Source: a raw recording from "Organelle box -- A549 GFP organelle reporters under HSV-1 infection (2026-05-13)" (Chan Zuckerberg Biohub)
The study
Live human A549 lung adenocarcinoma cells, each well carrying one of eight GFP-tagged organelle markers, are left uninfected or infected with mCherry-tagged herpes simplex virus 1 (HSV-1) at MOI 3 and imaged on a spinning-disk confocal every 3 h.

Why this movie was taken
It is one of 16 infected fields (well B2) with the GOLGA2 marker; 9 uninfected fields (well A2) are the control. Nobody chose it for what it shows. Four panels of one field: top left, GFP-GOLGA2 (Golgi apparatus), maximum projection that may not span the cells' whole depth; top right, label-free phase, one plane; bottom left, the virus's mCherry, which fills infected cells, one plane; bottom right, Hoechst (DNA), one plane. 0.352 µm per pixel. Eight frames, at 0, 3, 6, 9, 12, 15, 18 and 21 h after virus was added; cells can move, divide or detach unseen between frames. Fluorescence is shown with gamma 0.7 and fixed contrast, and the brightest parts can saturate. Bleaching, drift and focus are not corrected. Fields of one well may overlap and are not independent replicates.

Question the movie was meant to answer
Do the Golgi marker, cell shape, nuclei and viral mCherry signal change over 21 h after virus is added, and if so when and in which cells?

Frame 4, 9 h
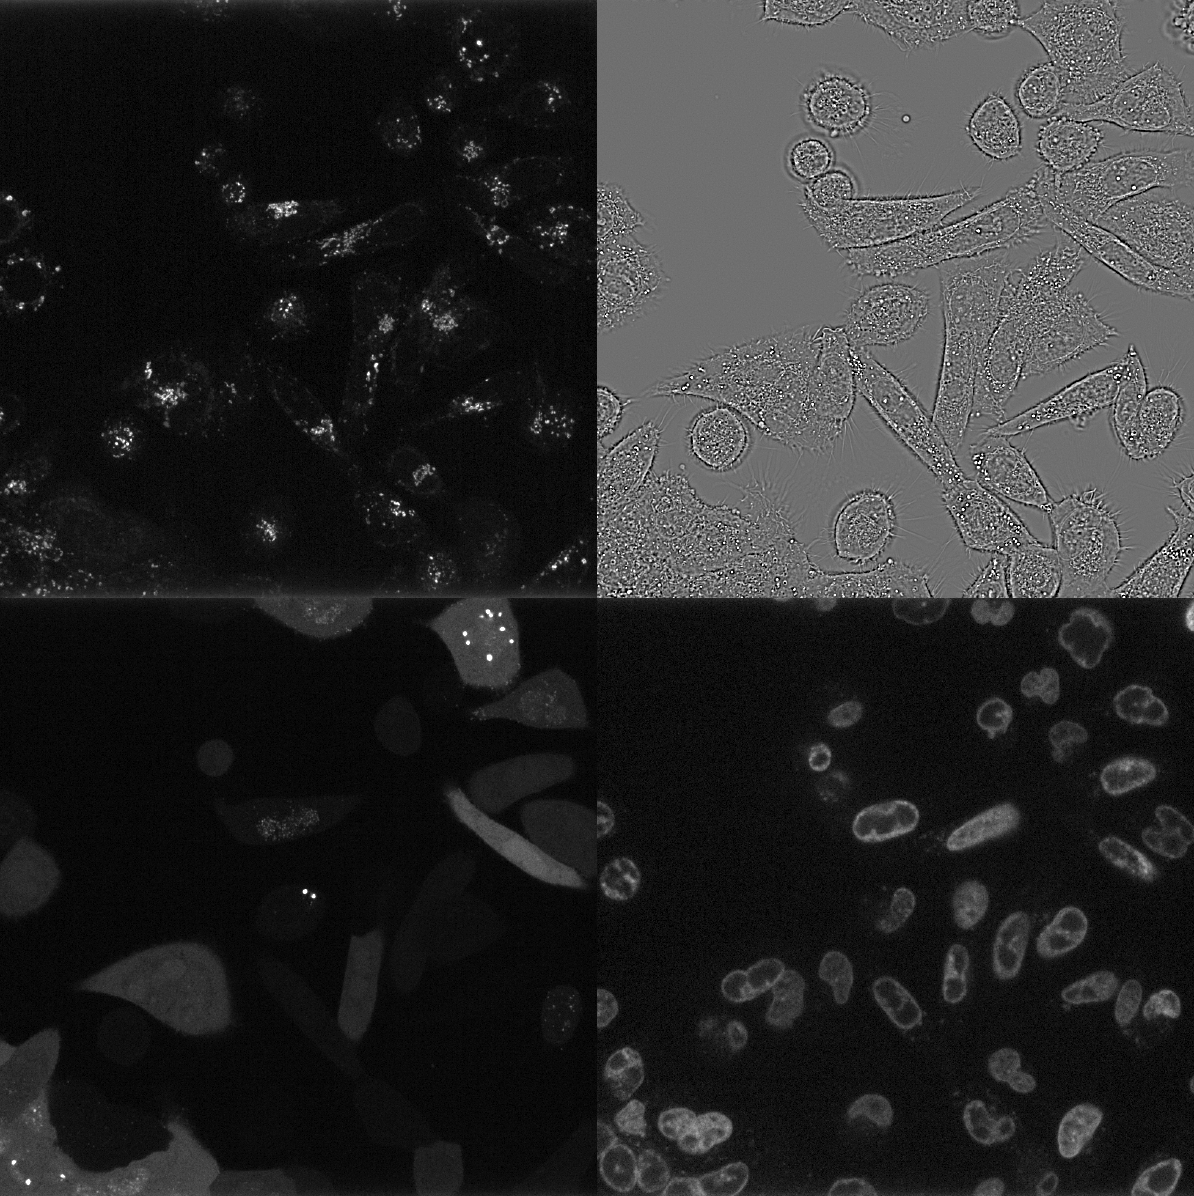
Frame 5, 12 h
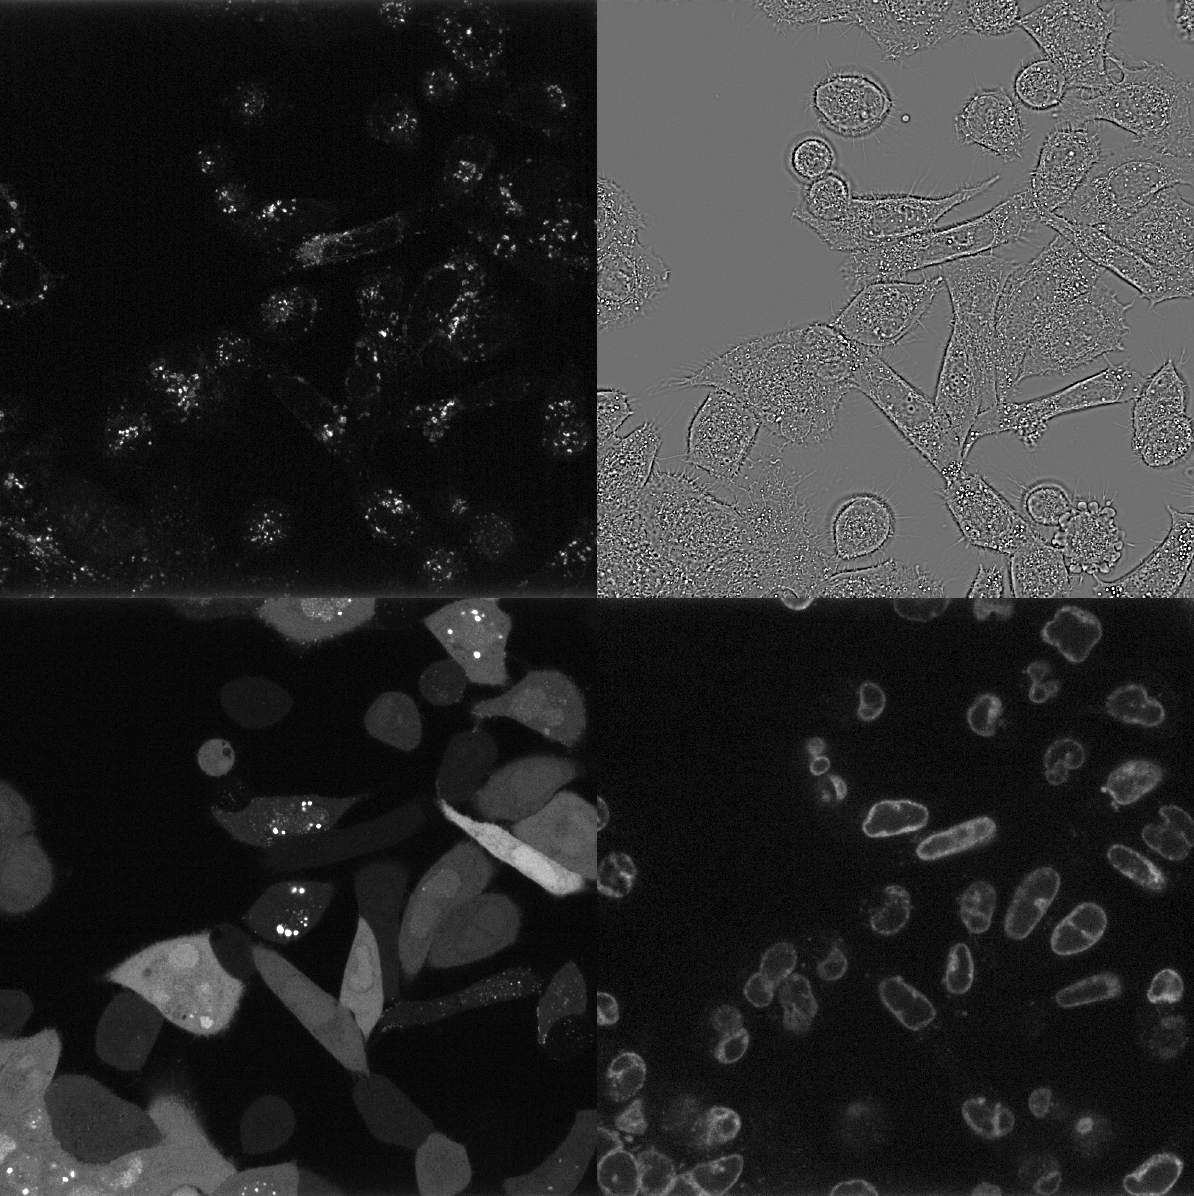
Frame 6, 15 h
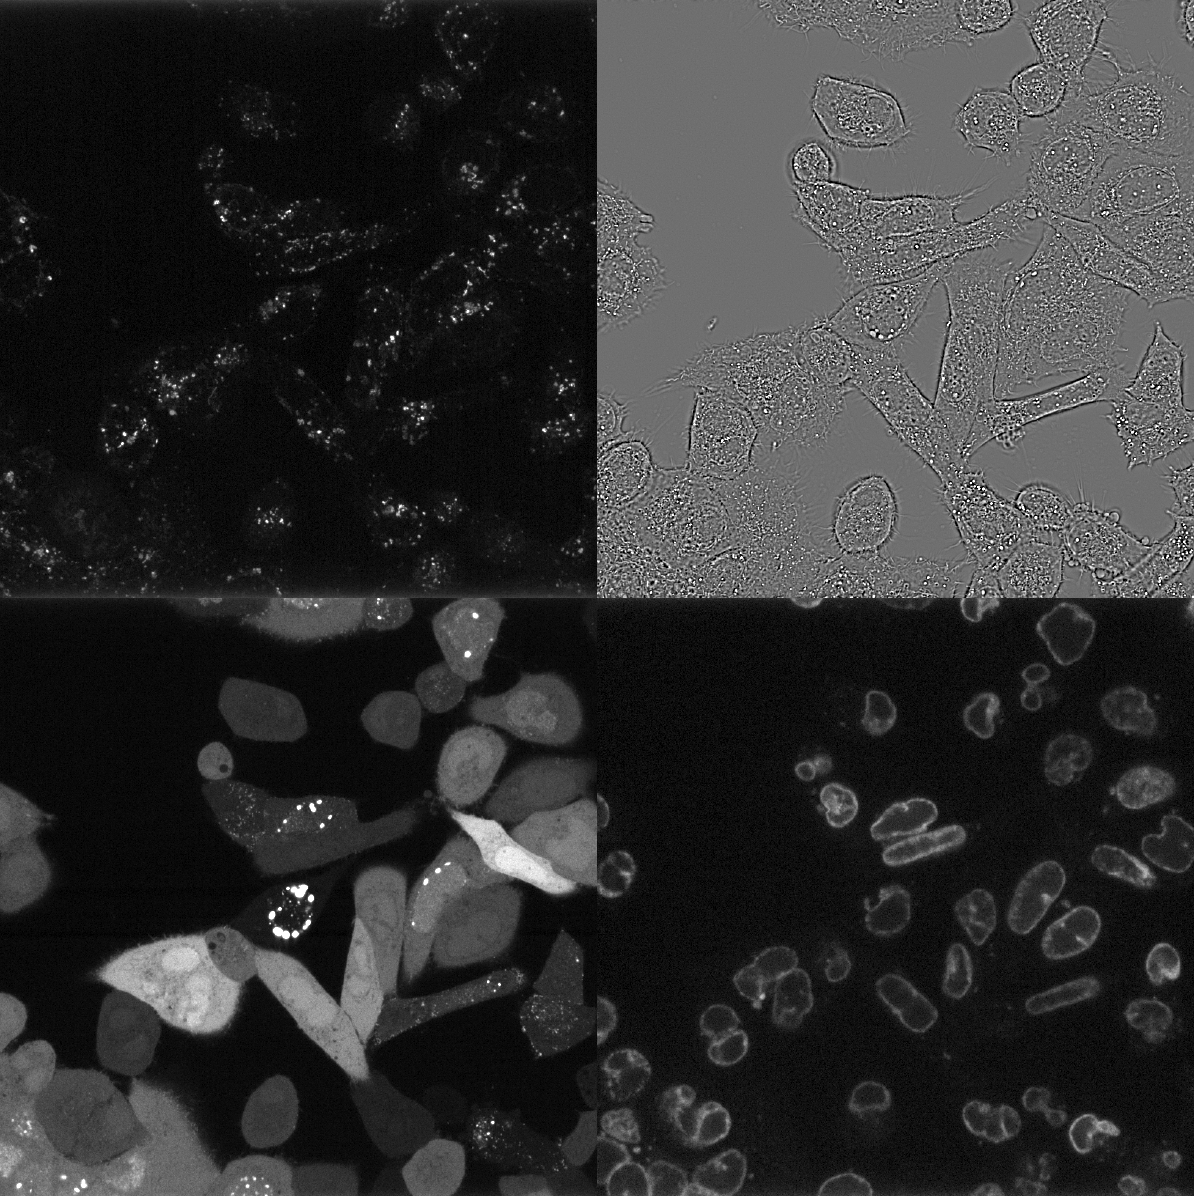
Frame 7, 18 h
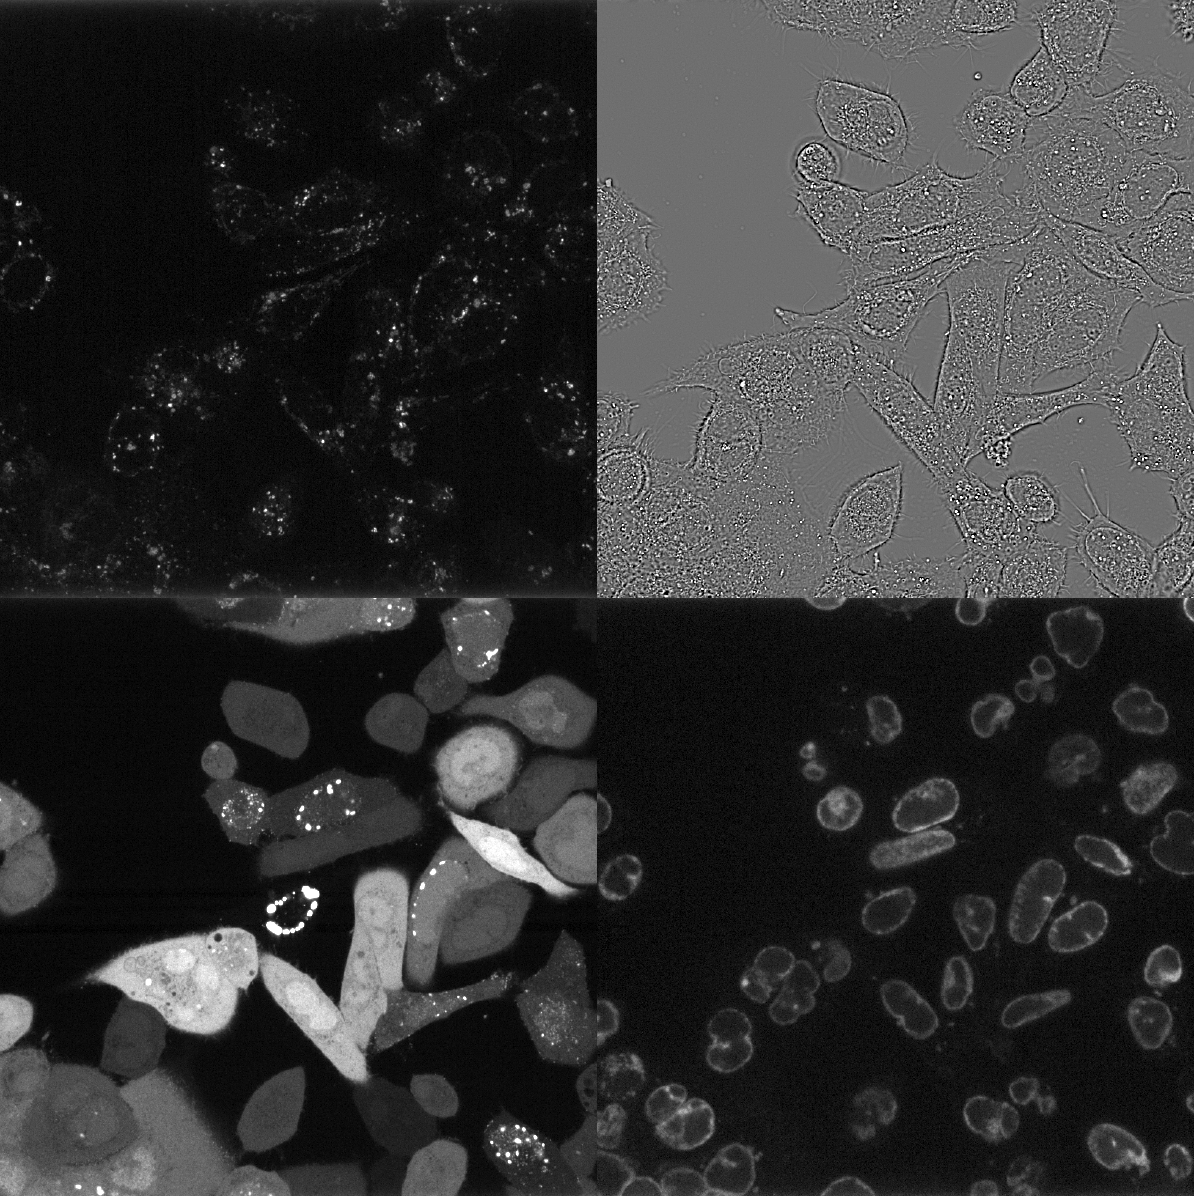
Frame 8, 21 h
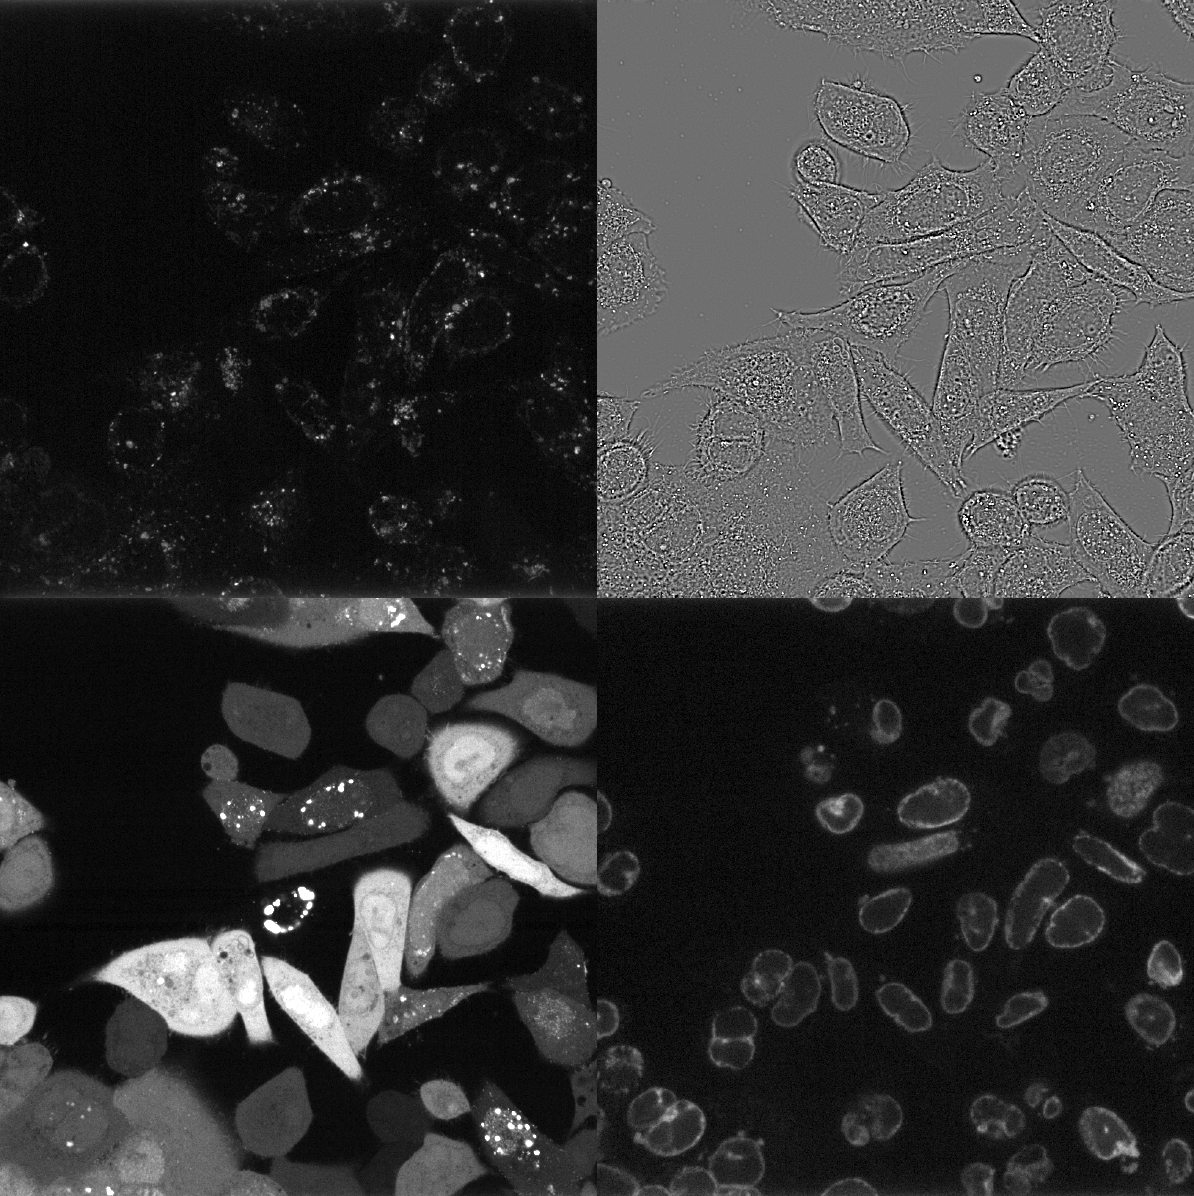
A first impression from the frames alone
Foci repeat one sequence in neighbouring cells: fine speckle, then fewer large foci, then the nuclear edge. Seen: the right cell of the pair has a fine speckle over its nucleus at 9 h, fewer large foci at 12-15 h and a peripheral arrangement by 18 h. Its left neighbour shows the speckle at 15-18 h and fewer large foci by 21 h, hours later. The bead-ring cell goes from two foci (9 h) to several (12 h) to an edge ring (15-21 h). Inference: this looks like an ordered process with a cell-specific start, such as coarsening by merging or exchange, followed by displacement as a replication compartment grows or attachment at the rim. Individual foci cannot be followed over 3 h gaps.

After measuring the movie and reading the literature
Viral specks give way to fewer, larger clumps
In some herpes-infected nuclei many tiny red dots are followed within hours by fewer, larger clumps, each cell on its own clock; movement of the clumps to the nuclear edge is not established, and fine-grained nuclei giving way to aggregates is already reported for a herpes capsid protein.

What fails comes first. The claim has three steps: speckle, fewer large foci, nuclear edge. One of the three named cells, the bead-ring cell, begins with two large foci and gains small interior ones later. The edge step is not established. For the right cell at 12 h one outline puts 85% of focus light near the rim, a wider one only 22% of foci, and a third gives an intermediate depth. In 13 tracked nuclei with large foci at several times, 7 moved outward (p = 0.37). First large foci in 27 census entries were 52% in the outer 40% of nuclear area, a small excess. I therefore withdraw the reading that large foci arise at the rim, except as an untested possibility.

What survives is the first transition. In the right cell, foci above 1 µm2 go from 0 to 5 between 9 and 12 h while the detected total falls; its left neighbour goes from 0 at 15 h to 5 at 21 h. A second detector agrees. Over four infected fields, up to 21 of 32 speckle-first entries later had fewer foci with at least two large ones. At least three of these are visibly fading or diffuse nuclei, so the true share is lower. It repeats in 3 of 3 other infected movies. The uninfected movie has no nucleus with two bright foci.

Could the recording have made it? mCherry is one plane with 3 h gaps, and foci can enter or leave the plane unseen. Hoechst edge sharpness stays steady, and neighbouring cells change at different times, which argues against a shared focus shift but not against movement within one cell. The GFP projection is not used. Saturation spoils the ring cell and makes the light rise in the right cell (at least six-fold) a minimum; merging of the visible speckle alone would not give that rise, but foci arriving from other planes could add to it.

The record names no tagged protein and has no paper. Cell-by-cell accumulation and aggregation of a tagged capsid-type protein is the best explanation, by inference. The nearest opened paper, PMC3432071, already reports VP26 nuclei passing, as a population, from single and grainy to aggregate, and finds the aggregates are not replication compartments. What remains is the same order within a living nucleus. Cause, merging, displacement and rim attachment are untested: that needs mCherry z-stacks every few minutes with lamin and ICP8 markers. One well, four fields: a small result.

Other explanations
1. Changing optical plane. Against: whole-field Hoechst edge sharpness is steady (4.64-5.27, 9-21 h) and the right nucleus keeps sharp edges (176-214); neighbours in one frame change at different times. For: single plane, cells move and flatten, left nucleus is round early. 0.1 for the main change, 0.3 for part of counts and positions.
2. Pure coarsening at constant material. Against: six-fold in-plane light rise, although entry from other planes is possible. Left cell 18->21 h (foci 14->8, light 73->93) allows merging. 0.1 as sole cause.
3. New foci grow while speckle fades, no conversion. Not excluded: they coexist, and the ring cell had no seen speckle. 0.4, a form of the best explanation.
4. Displacement by a growing replication compartment. Outward trend 7 of 13, p = 0.37. Some single nuclei fit (B_2_3 y353 x208: 0.57 -> 0.34; B_2_13 y256 x483: 0.47 -> 0.28). 0.15.
5. Saturation or display. Fixed contrast, none in the uninfected movie; blurs the ring cell. 0.03.

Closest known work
NEAREST: PMC3432071 (opened). HSV-1 VP26 in fixed Vero cells sorted into none / single / grainy (many capsids filling the nucleus) / aggregate, counted at 4-12 h; GFP-VP26 aggregates in 25% of nuclei at 6 h and 70% by 10 h; wild type aggregates late too; large aggregates sometimes look made of smaller entities; not replication compartments or PML bodies; electron microscopy found no capsids inside. Same: fine-to-aggregate order, cell-to-cell spread. Left as new: only that the same living nucleus passes from fine to large foci, at 3 h resolution, with an unnamed mCherry tag.
PMC4664988 (opened): review; nuclear capsid-protein aggregates are dead-end, favoured by dimerising tags.
PMC7948757 (opened): single-cell staging of HSV-1 in live and fixed cells, other reporters; asynchrony known.
PMC12716837 (opened): eYFP-VP26 puncta at 16 h, fixed; cells progress at different rates.
PMC2913958 (opened): VP26 mutation and capsid aggregation; no ordered time course in the passages read.
Not opened, abstracts in a check: PMC5473834, PMC6832731 (chromatin marginalisation), PMC12262588 (nuclear fluidity and condensates).

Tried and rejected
My first draft said that large foci are peripheral when first seen. Withdrawn as a finding: three outlines disagree for the right cell. With the traced outline, first-large rim shares were high in hand-picked nuclei (right cell 85% vs null 44%; B_2_3 binucleate 100% vs 43%; B_2_13 upper 100% vs 43% and right 78% vs 40%; ring 100% vs 64%) but not in the left cell (51% vs 45%) or the B_2_3 long nucleus (14% vs 52%). Pooled bright foci, outer 40% of area: 39, 47, 49, 57, 54% at 9-21 h; dim foci 44-54% alike.
Failed masks: Otsu merged the right nucleus with its neighbour from 15 h; the automatic masks do so at 15-18 h and merge the B_2_3 binucleate; traced outlines failed in the right cell at 15 h and in crowded B_2_13 nuclei. First census (150 candidates) was mostly noise; the second (37) missed nuclei already holding a bright focus. Its visual scoring was not blinded and is not used as a count.

